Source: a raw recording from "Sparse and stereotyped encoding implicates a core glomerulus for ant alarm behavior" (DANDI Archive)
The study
The authors image odour-evoked calcium signals in the antennal lobe, the first smell centre of the brain, in living clonal raider ants (Ooceraea biroi). They ask how alarm pheromones are represented across its glomeruli and how alike this is between individuals. The collection covers several ants given alarm pheromones, general odorants or paraffin oil (negative control).

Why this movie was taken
It is one trial of the unilateral alarm pheromone set: 3% 4-methyl-3-heptanone, given from 2.3 to 7.3 s to a female worker 97-104 days into adulthood (ObirOrco-QF2, 15xQUAS-GCaMP6s, ie1-DsRed). GCaMP6s in olfactory sensory neuron axons brightens as calcium rises. Right antennal lobe; up is lateral, right anterior, though the picture may be rotated or mirrored. Left panel: fluorescence, dim planes brightened. Right panel: largest rise (dF/F) among the planes over the first two volumes, black 0% or less, white +150%; falls are not shown, and movement or depth drift can cause speckle, patches or bright edges. Each frame is a maximum projection of 8 of 33 planes (35-140 µm deep, 15 µm apart), so depth is lost. Sideways movement was corrected per plane; bleaching was not corrected. 40 volumes, about 1.2 s apart, 0 to 47.18 s; 0.385 µm per pixel.

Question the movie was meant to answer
Does fluorescence in the antennal lobe change around the odour stimulus and, if so, where, when and for how long?

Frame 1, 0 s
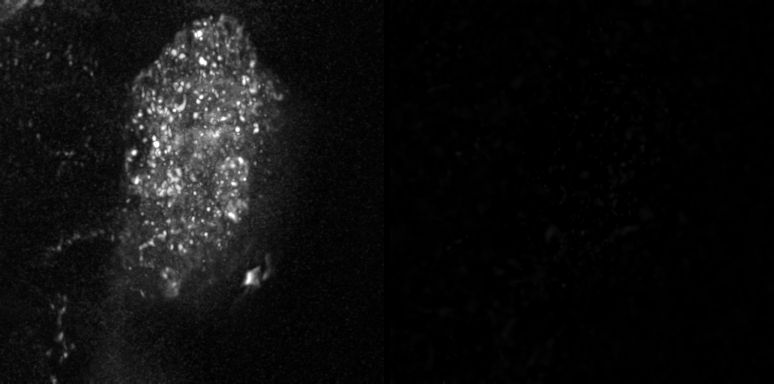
The antennal lobe is at rest, and its sensory axons are waiting for an odour that arrives at 2.3 s. Olfactory sensory neurons in the antenna pair one odorant receptor with the co-receptor Orco to form an odour-gated cation channel. In insects generally, neurons sharing a receptor converge on the same glomerulus, where they synapse onto projection neurons and local interneurons. Odour binding triggers spikes, which open calcium channels in the axon terminals. GCaMP6s here is driven in Orco neurons, so it reports this input to the lobe rather than the output of projection neurons.

Raider ants have roughly 500 glomeruli, and the trial asks which of them 4-methyl-3-heptanone, an alarm pheromone, recruits: a few dedicated ones or a broad set.

For now, resting GCaMP6s outlines the lobe as a compact, elongated neuropil. Its dense bright puncta are probably axon varicosities and terminals, with some rounded clusters that suggest glomeruli, though superimposed depths blur their borders. Steady brightness reflects indicator level and axon density as well as resting calcium, so bright spots need not be active. The dF/F panel is almost empty, as expected because this volume helps define the baseline; silence therefore cannot be read from it alone.

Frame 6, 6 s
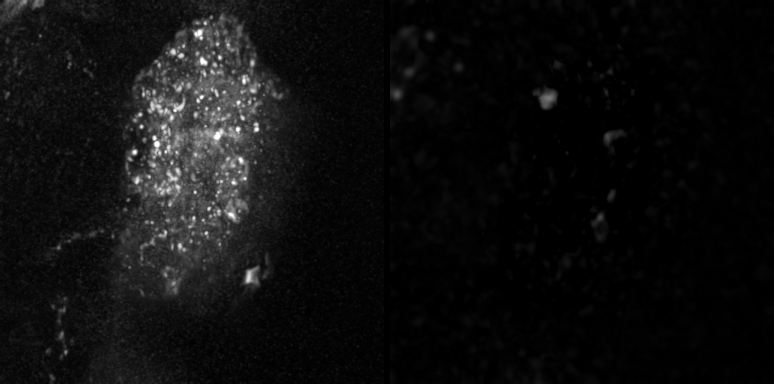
The alarm pheromone is now driving calcium into a small set of sensory axons, while most of the lobe's sensory input shows no clear rise. With odour on since 2.3 s, the lobe stays near baseline at 4 s. Faint rises appear at 5 s and become distinct by 6 s: a compact patch in the upper lobe, another midway down that matches a visibly brightening spot in the fluorescence, and weaker ones farther down. Their size and compactness suggest individual glomeruli, where axons sharing a receptor would load with calcium together, but the projection cannot prove their borders or number. In another trial of this ant with the same odour, the upper patch starts at the same moment and place, which supports a true odour response.

The first clear rise lies outside the lobe, where a few spots, some in a short beaded line, brighten abruptly at 5 s. The same spots light up at the same time in that other trial, so they probably report odour-locked calcium in labelled processes there rather than chance drift; which cells these are is unknown.

The lag of about 2.5 s probably combines odour travel to the antenna, calcium build-up, GCaMP6s kinetics and slow volume sampling. The weakest patches in the lobe still need to persist before counting as responses.

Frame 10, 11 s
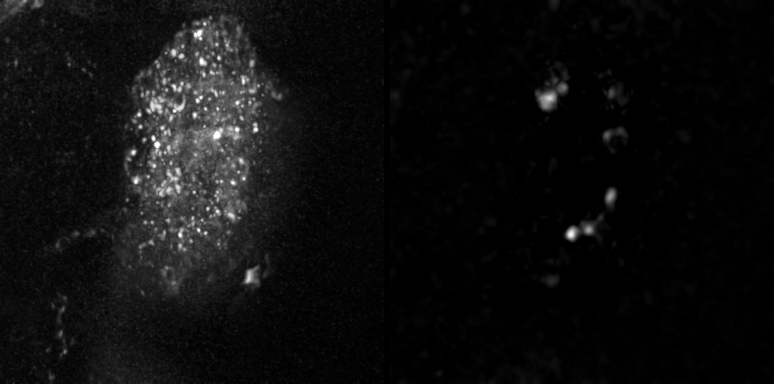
The responding sensory axons hold their calcium high after the odour ends at 7.3 s, and a few more join them, so the response is still building yet confined to a small part of the lobe. The upper patch strengthens by 7 s and then stays nearly level, while a small round neighbour grows steadily beside it. The midway patch persists, and the elongated one farther down strengthens by 8 s and then holds. In another trial of this ant with the same odour, the upper and elongated patches follow almost the same course, and the upper's neighbour and a midway arc recur more weakly. The beaded spots outside the lobe fade, a brief response that ends while the lobe's continues.

A compact lower spot emerges at 8 s and is the brightest by 11 s, with its neighbour also intensifying. Slow GCaMP6s decay can explain persistence but not this late growth. Lingering odour, prolonged receptor firing or release from presynaptic inhibition could; in flies, some sensory axons respond only after odour offset (PMC5960692). Nearby axon spots stay in place as the pair brightens, so depth drift is not its simplest cause. Yet the other trial shows no rise there, so the pair may be variable, lie outside the planes sampled then, or not depend on the odour alone. The faint speckle in the upper lobe and the lowest, flickering patch remain uncertain.

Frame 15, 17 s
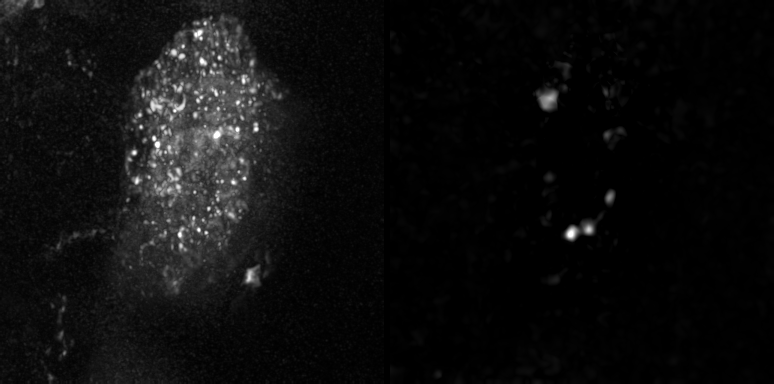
The odour response has stopped spreading, and the responding sensory axons are starting to recover at different rates. The left member of the lower pair is strongest at about 12-13 s and still strong at 17 s, nearly 10 s after odour offset, while the upper member reaches a plateau at about the same time and holds it. The upper patch dims only slightly, while its small round neighbour has largely faded. The midway patch also weakens, and the elongated one declines slowly after 13 s.

Because all these axons carry the same indicator, slow GCaMP6s decay alone does not readily explain the divergence. Axons with more sensitive receptors might keep firing as residual pheromone thins, while others fall below threshold; differences in calcium clearance or presynaptic inhibition are alternatives. Bleaching could exaggerate the declines, and the brightest spot is clipped at the display limit, which flattens its peak.

The lower pair's fixed position and sustained signal favour a real rise over brief movement, though lasting depth drift is not excluded. Faint new spots at 17 s need to persist before they count as recruitment.

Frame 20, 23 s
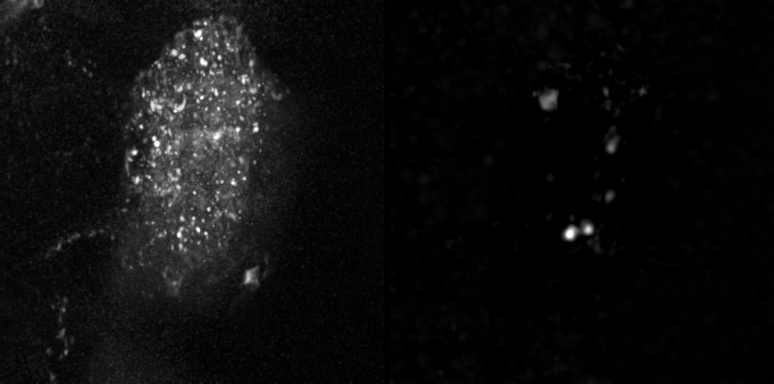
The pheromone response is now a long, slow decay: no strong new patch of sensory axons joins, and the lower pair still holds high calcium at 23 s, almost 16 s after odour offset. Its steady position strengthens the case for a real, prolonged response, probably from residual odour or persistent receptor firing, although lasting depth drift remains possible. The upper patch dims gradually and the elongated one weakens further, so recovery remains uneven.

The midway patch stops fading: from 19 s it brightens again and extends downward. A delayed neighbouring glomerulus could do this, but a nearby bright axon spot dims while the surrounding texture shifts, so depth drift is at least as likely.

The same drift could explain the scattered rises in the upper lobe that outlast 21 s, since they are faint and irregular. Some faint spots seen at 17 s have gone, so they do not count as recruitment. Most of the lobe's input still shows no rise.

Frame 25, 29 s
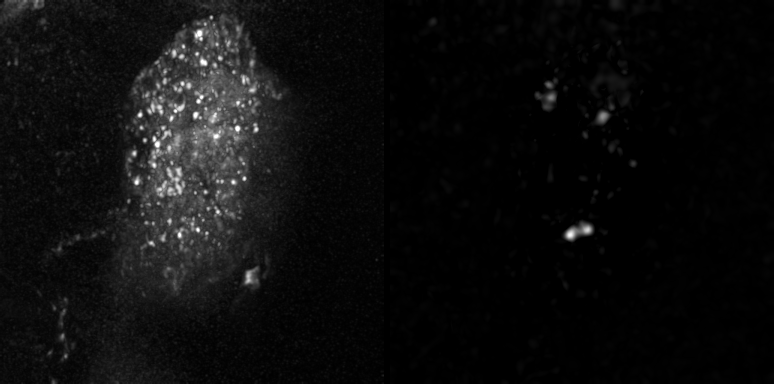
The pheromone response keeps winding down, with calcium in the lower pair of axon patches still well above baseline at 29 s, almost 22 s after odour offset. The pair dims only modestly and now looks joined, while the elongated patch fades almost to nothing. This supports uneven recovery, probably because some receptors stay engaged by residual odour or keep firing longer.

The upper patch weakens and breaks into small pieces, and the midway patch fades again. A glomerulus would be expected to decline more uniformly, so some of this probably reflects its axons shifting through the sampled planes. Resting texture changes too: a rounded mid-lobe cluster becomes clearer by 25 s with little matching rise.

A compact spot appears above the midway patch at 28 s and brightens by 29 s, alongside a faint diffuse rise in the upper lobe from 27 s. So late an onset makes depth drift or spontaneous activity likelier than odour recruitment.

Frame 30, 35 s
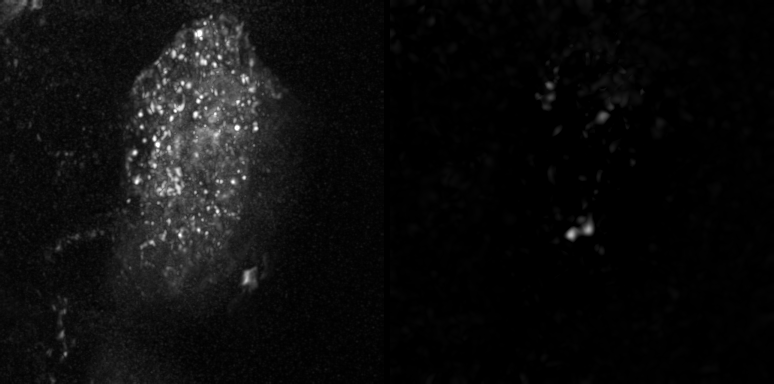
The sensory axons of the lower pair still hold raised calcium at 35 s, almost 28 s after odour offset, but their rise has shrunk by about a quarter since 29 s, so this slow response is now clearly declining. A brief shift in the tissue helps separate it from drift. At 33 s the rounded mid-lobe cluster, which had become clearer by 25 s, fades, and most of the upper-lobe speckle vanishes with it. The brain has probably moved back toward its baseline depth. The lower pair survives as two distinct spots, as expected of two neighbouring axon groups with lasting calcium, so their joining at 29 s was probably not spreading activity.

The upper patch also becomes a single compact patch at 33-34 s, then fragments again at 35 s as the cluster and speckle return. This supports a weak, persistent response broken up by movement. The late spot above the midway patch loses about half its strength by 31-33 s but does not vanish, then partly recovers. Its weakening begins just before the shift, so drift may explain only part of it; spontaneous activity remains possible. No new recruitment is convincing.

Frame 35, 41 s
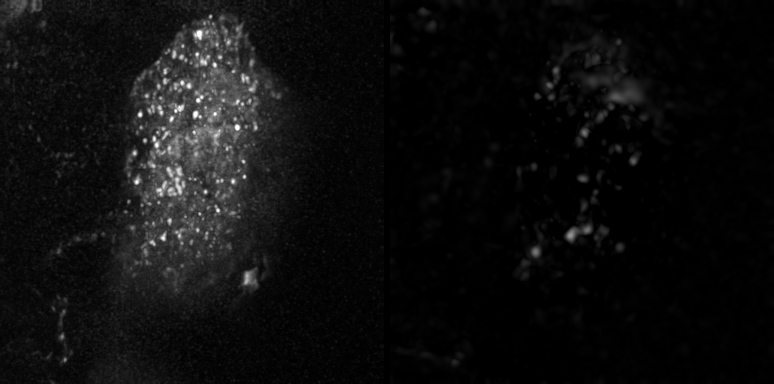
The sensory axons of the lower pair hold the clearest lasting calcium rise in the lobe, still present at 41 s, almost 34 s after odour offset. Both spots dim: the lower member loses about a fifth of its rise since 35 s, while the upper one loses about a third and begins to break up.

Around them, small rises multiply through the lobe, probably because the brain is drifting in depth again rather than because more receptors are being recruited. Rises also appear over dim structures outside the lobe, including the thin strand below it, and the mid-lobe axon texture changes at the same time. The late spot above the midway patch fades after 39 s as spots just below it strengthen, which favours axons moving through the sampled planes over one glomerulus staying active.

Two changes build more steadily: a spot beside the lower pair from 36 s, peaking near 40 s, and a smooth, broad glow in the upper lobe. Delayed or spontaneous input could produce either, but their timing fits drift equally well.

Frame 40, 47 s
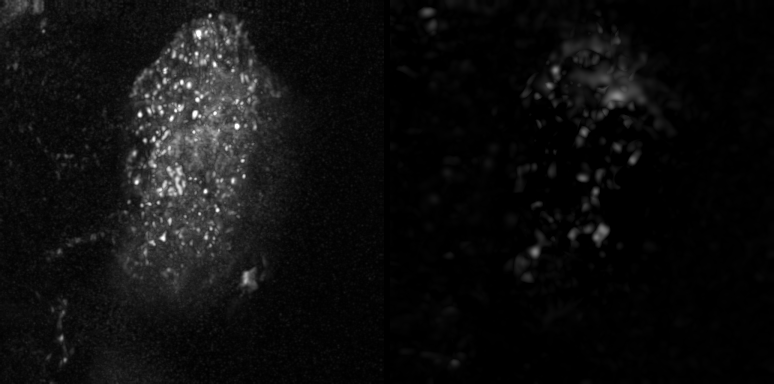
The long calcium rise in the lower pair of axon patches is finally fading. The upper member dims and breaks into fragments by 47 s, almost 40 s after odour offset, while the lower member weakens to about half its level at 41 s but still holds some calcium above baseline. Such slow recovery could come from lingering odour or prolonged receptor firing.

Just beside the upper member, another spot strengthens from 42 s and outshines it by 47 s. This exchange between neighbours suggests that depth drift is bringing different axons into the sampled planes, so drift may also account for part of the pair's apparent decline.

The diffuse upper-lobe rise grows and gains a brighter core at 46-47 s, but it spills past the lobe's edge as rises outside the lobe strengthen again. Drift therefore explains it better than late odour recruitment, although spontaneous input cannot be excluded. Overall, the trial supports sparse sensory input, with the early upper and elongated patches the firmest odour responses because they recur in another trial of this ant. The pair's longer rise does not recur there, and the late spread is unreliable as a map of activity.

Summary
Olfactory sensory neurons carry odour information from the antenna into antennal lobe glomeruli, and GCaMP6s reports calcium in their axons. The lobe was near baseline at 0-4 s, although 4-methyl-3-heptanone was given from 2.3 s. Spots outside the lobe brightened first, at 5 s, and faded by about 12 s. In the lobe, faint rises at 5 s became distinct by 6 s in an upper patch, a midway patch and weaker lower ones, probably individual glomeruli. After odour ended at 7.3 s, the elongated patch strengthened and a lower pair emerged from 8 s; one member was strongest at 12-13 s, while the other held a plateau to about 29 s. Recovery was uneven. The upper patch's small neighbour had largely faded by 17 s and the elongated patch by 29 s, while the lower pair stayed raised past 41 s and broke up by 47 s. Lingering odour or prolonged receptor firing could sustain it. From about 19 s, and strongly after 36 s, probable depth drift added rises inside and outside the lobe, so late spread is not reliable activity.

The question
Partly answered. Fluorescence rises after odour onset in a few compact places, while most of the lobe shows no clear rise. Frames at 5-13 s show this best: the upper, midway and elongated patches start during odour, and the lower pair builds after it. In another trial of this ant with the same odour, the upper and elongated patches recur with nearly the same timing and size, which makes them the firmest responses; they last roughly 20-30 s. The lower pair does not recur there. Its survival through the tissue shift at 33 s supports a real calcium rise of at least about 30 s, but its link to the odour is unproven and its end is obscured by drift at 41-47 s. The projection cannot count or identify glomeruli, falls are hidden, and without the paraffin oil control odour specificity is not shown.

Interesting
First, the lower pair's calcium outlasts odour by over 30 s, yet the same odour did not evoke it in another trial. In fly sensory axons, too, the activity pattern after odour differs from that during it and repeats poorly between trials (PMC5960692). This could be a variable trace of alarm, residual pheromone, spontaneous activity, or axons missed by the other trial's planes; I am fairly confident it persists, but not why. Repeated trials with denser depth sampling, a photoionisation detector and antennal spike recording would separate these.

Second, axon groups differ in timing: the lower spot appears only at 8 s, and the upper patch outlasts its small neighbour, an order also seen in the other trial. Receptor sensitivity or presynaptic inhibition could set this. I am moderately sure of the difference; trials across concentrations, with and without GABA receptor blockers, would test it.

Third, spots outside the lobe, some in a beaded line, respond first and most briefly, and the same spots do so in the other trial. They may be labelled processes of another brain region, or tissue displaced by an odour-triggered movement. I am confident of the timing, not the identity. Imaging that region with the red marker and a paraffin oil control would help.

